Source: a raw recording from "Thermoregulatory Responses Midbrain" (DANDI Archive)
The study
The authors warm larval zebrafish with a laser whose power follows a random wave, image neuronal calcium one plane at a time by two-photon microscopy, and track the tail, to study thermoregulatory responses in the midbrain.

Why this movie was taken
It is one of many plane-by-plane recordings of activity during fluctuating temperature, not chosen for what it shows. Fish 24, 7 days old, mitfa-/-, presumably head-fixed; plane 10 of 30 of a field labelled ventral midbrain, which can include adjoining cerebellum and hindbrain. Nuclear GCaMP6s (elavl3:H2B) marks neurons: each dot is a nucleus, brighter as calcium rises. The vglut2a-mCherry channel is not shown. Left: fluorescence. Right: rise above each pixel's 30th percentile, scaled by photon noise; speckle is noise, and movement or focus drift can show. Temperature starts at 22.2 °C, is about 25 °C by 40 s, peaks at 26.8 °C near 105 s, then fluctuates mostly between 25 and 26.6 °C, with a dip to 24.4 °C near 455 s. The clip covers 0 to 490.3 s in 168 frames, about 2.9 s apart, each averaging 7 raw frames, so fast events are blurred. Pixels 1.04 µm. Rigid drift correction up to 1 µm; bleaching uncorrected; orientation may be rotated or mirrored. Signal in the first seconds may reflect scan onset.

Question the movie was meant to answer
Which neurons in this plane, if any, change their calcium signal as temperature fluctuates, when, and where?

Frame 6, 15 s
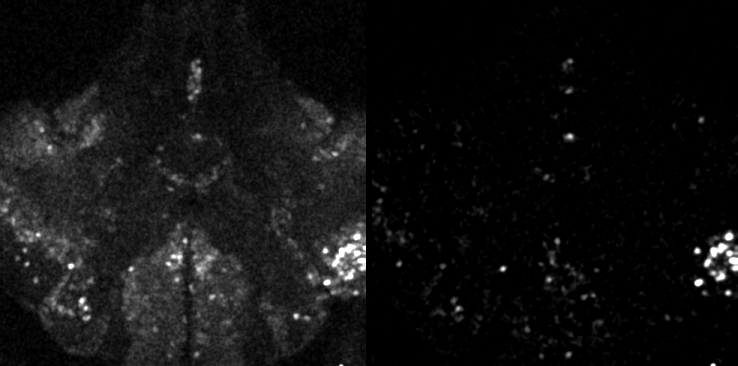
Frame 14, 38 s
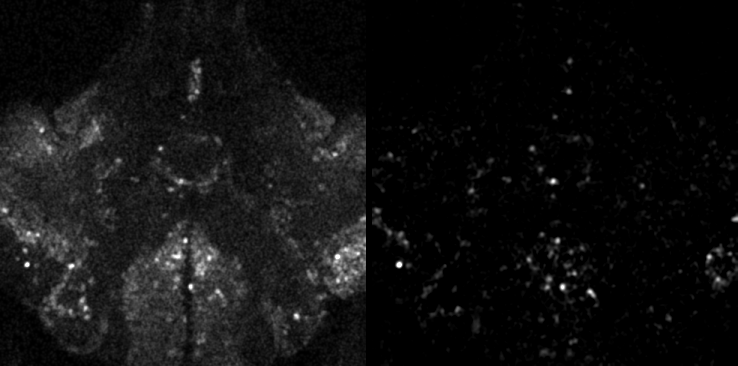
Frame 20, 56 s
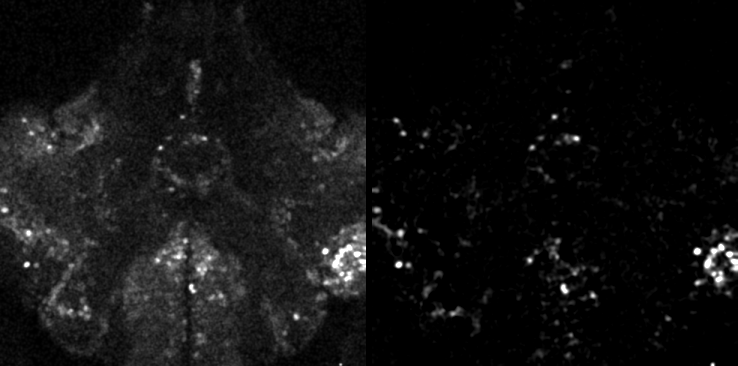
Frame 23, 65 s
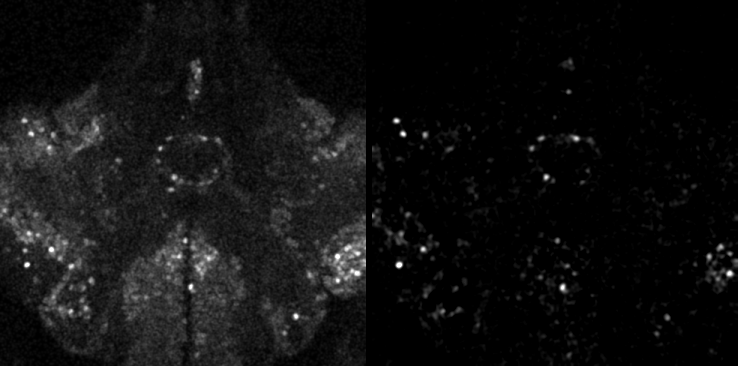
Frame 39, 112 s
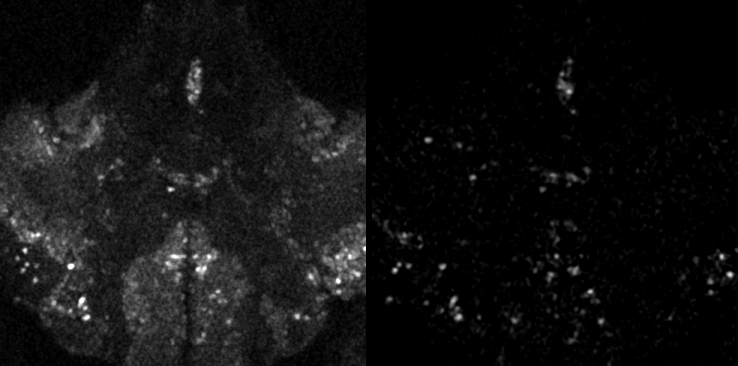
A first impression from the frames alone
Large recurrent bursts in one lateral group without an equal partner across the midline. Seen: dozens of packed nuclei light together near 20, 56, 94, 170, 244, 326 and 396 s and are weak between. The opposite side shows no comparable simultaneous burst. The first two occur with a still tail. Early spacing is 35-38 s, then irregular (about 70-80 s). Some falls in temperature are skipped (141 s), and 396 s has no clear thermal trigger. Inference: a locally recurrent assembly with spontaneous events that thermal input biases but does not set.

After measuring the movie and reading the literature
One-sided midbrain cell bursts, mostly independent of temperature
In one young zebrafish, 10 to 18 of 24 measured nerve cells at one side of the midbrain lit up together ten times in eight minutes, with little dependence on the warming or on tail movement; this resembles bursts already described in the fish's visual midbrain, and the tilted picture cannot show whether the other side truly lacks a partner.

The claims that the bursts are spontaneous and one-sided need tests that cannot be run here: a constant-temperature recording, neighbouring planes, an atlas and eye tracking. What is seen is narrower.

A cluster of packed neuronal nuclei at the right edge of this ventral midbrain plane bursts ten times between 23 and 479 s, with 10-18 of 24 segmented nuclei active each time. A smaller event occurs at 170 s. Shifting cells independently in time never gave more than 15 coactive cells or six peaks. The first reader's list is right but incomplete.

The main danger is focus. The plane steps at about 105-130 s and makes excursions near 170, 244 and 463 s, and two bursts lie near excursions. For all ten peaks there are quiet frames at a similar focus, judged from tissue to the left or near the group. Focus alone therefore does not make the bursts. Those frames were selected as quiet, however, and local focus or structure components share 23% of the group's variance, above the 15% chance limit, so some amplitude may be focus. The display averages 7 raw frames (2.9 s) and smooths by 1 px. This hides fast order within a burst, but would not create synchrony lasting several frames. The right-hand baseline panel was not used for measurement. Early saturation only lowers amplitudes.

The left tissue does not join: at most 21% of its cells are active during a right event. This does not establish asymmetry. The left mirror position shows sparse nuclei in neuropil-like tissue and the right a packed layer cut by the frame, as in a rolled fish. Nor are the bursts strictly local: 7 of 95 central-wedge cells follow them.

Tail movement does not predict the bursts (r=0.06), and 35 s of temperature history explains about 1%. There is a weak relation to cooling (-0.28, p=0.007 from 29 s, uncorrected), but p=0.10 after 117 s, and 5 of 12 coolings pass without a burst. In fish 10 a similar patch shows no such relation. 'Biased but not set' is compatible with the data; the bias is unproven.

Of five other fish, one at a similar level has seven left-side events with weak right participation, though its sides correlate at 0.39 after focus correction. The other four are at different depths, and synchrony of this size is ordinary in the dataset.

From landmarks I infer tectum or adjoining midbrain. Recurring compact tectal assemblies are well described (PMC6021757, nearest; PMC6161857; PMC8075578). The source paper (PMC10310322) models single cells and, in the parts read, does not mention these bursts. This is a real, probably ordinary case of a known phenomenon.

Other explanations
1. Cooling-driven assembly as the main driver, about 15%. For: correlation with the preceding 9-s temperature change is -0.28, p=0.007 from 29 s (one of several predictors tried, uncorrected); 7 of 12 coolings have a burst nearby, chance mean 4.1, p=0.06. Against: p=0.10 after 117 s; 5 of 12 coolings are skipped, including the dip at 455 s; bursts at 23 and 396 s lack cooling; fish 10's patch shows no such relation (p=0.29 and 0.42).
2. Focus shift or heating expansion as the full explanation, less than 5%; as a partial contributor to amplitude, quite possible (23% shared variance against a chance 95th percentile of 15%). Same-focus frames without bursts exist for all 10 peaks.
3. An unrecorded sensory or eye-movement input to one side (scan light, scanner sound), about 10%. Not testable here.
4. A true functional left-right asymmetry, about 5%. The left mirror position shows sparse nuclei in neuropil-like tissue while the right is packed, so unlike regions are compared. Neither shown nor excluded.

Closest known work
- PMC6021757 (opened, passages), the nearest: review of spontaneous tectal activity. Same: compact neuronal groups that activate together without stimulation, with centroids on one tectum. It reports that assemblies preceding turn-like tail flips were in the contralateral tectum in 93% of cases. Differs: no warming, and here there is no clear tail link. Left as new: only that such bursts appear in a ventral plane during fluctuating warming with little dependence on it.
- PMC6161857 (opened, passages): spontaneous synchronous bursts of tectal assemblies, including after bilateral eye removal. Same: local recurrent bursting. Differs: mainly a model, no temperature.
- PMC8075578 (opened, passages): spontaneous and evoked tectal assemblies from 4 to 15 dpf, in one tectum. Same: recurring coactive groups at this age. Differs: no left-right comparison, visual stimuli.
- PMC10310322 (opened): source of the dataset. Same: recordings and stimulus. Differs: it models single-neuron coding, not ensemble bursts.

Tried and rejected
- Focus shift as the sole source: rejected by same-focus quiet frames using global and local indices, with the limit that those frames were selected as quiet.
- Independent cells coinciding by chance: rejected (18 cells against a null maximum of 15; 10 peaks against a maximum of 6).
- Left group as an independently synchronous partner: mostly focus (52% of the variance of its mean trace; 0.17 to 0.06).
- Regular 35-s rhythm: only two 35-s intervals, then 15-88 s.
- Strict temperature control: R2 0.01. The full-trace p of 0.00 with raw temperature reflects the initial warming ramp; it is 0.07 from 29 s and 0.36 from 117 s.
- Cooling bias repeating in fish 10: not found.
- Unusual strength: highest patch synchrony in this plane (0.20), but patches in the other movies reach 0.23-0.36 (no focus correction).
- The first cell-trace script ran out of memory and was rewritten as a check.

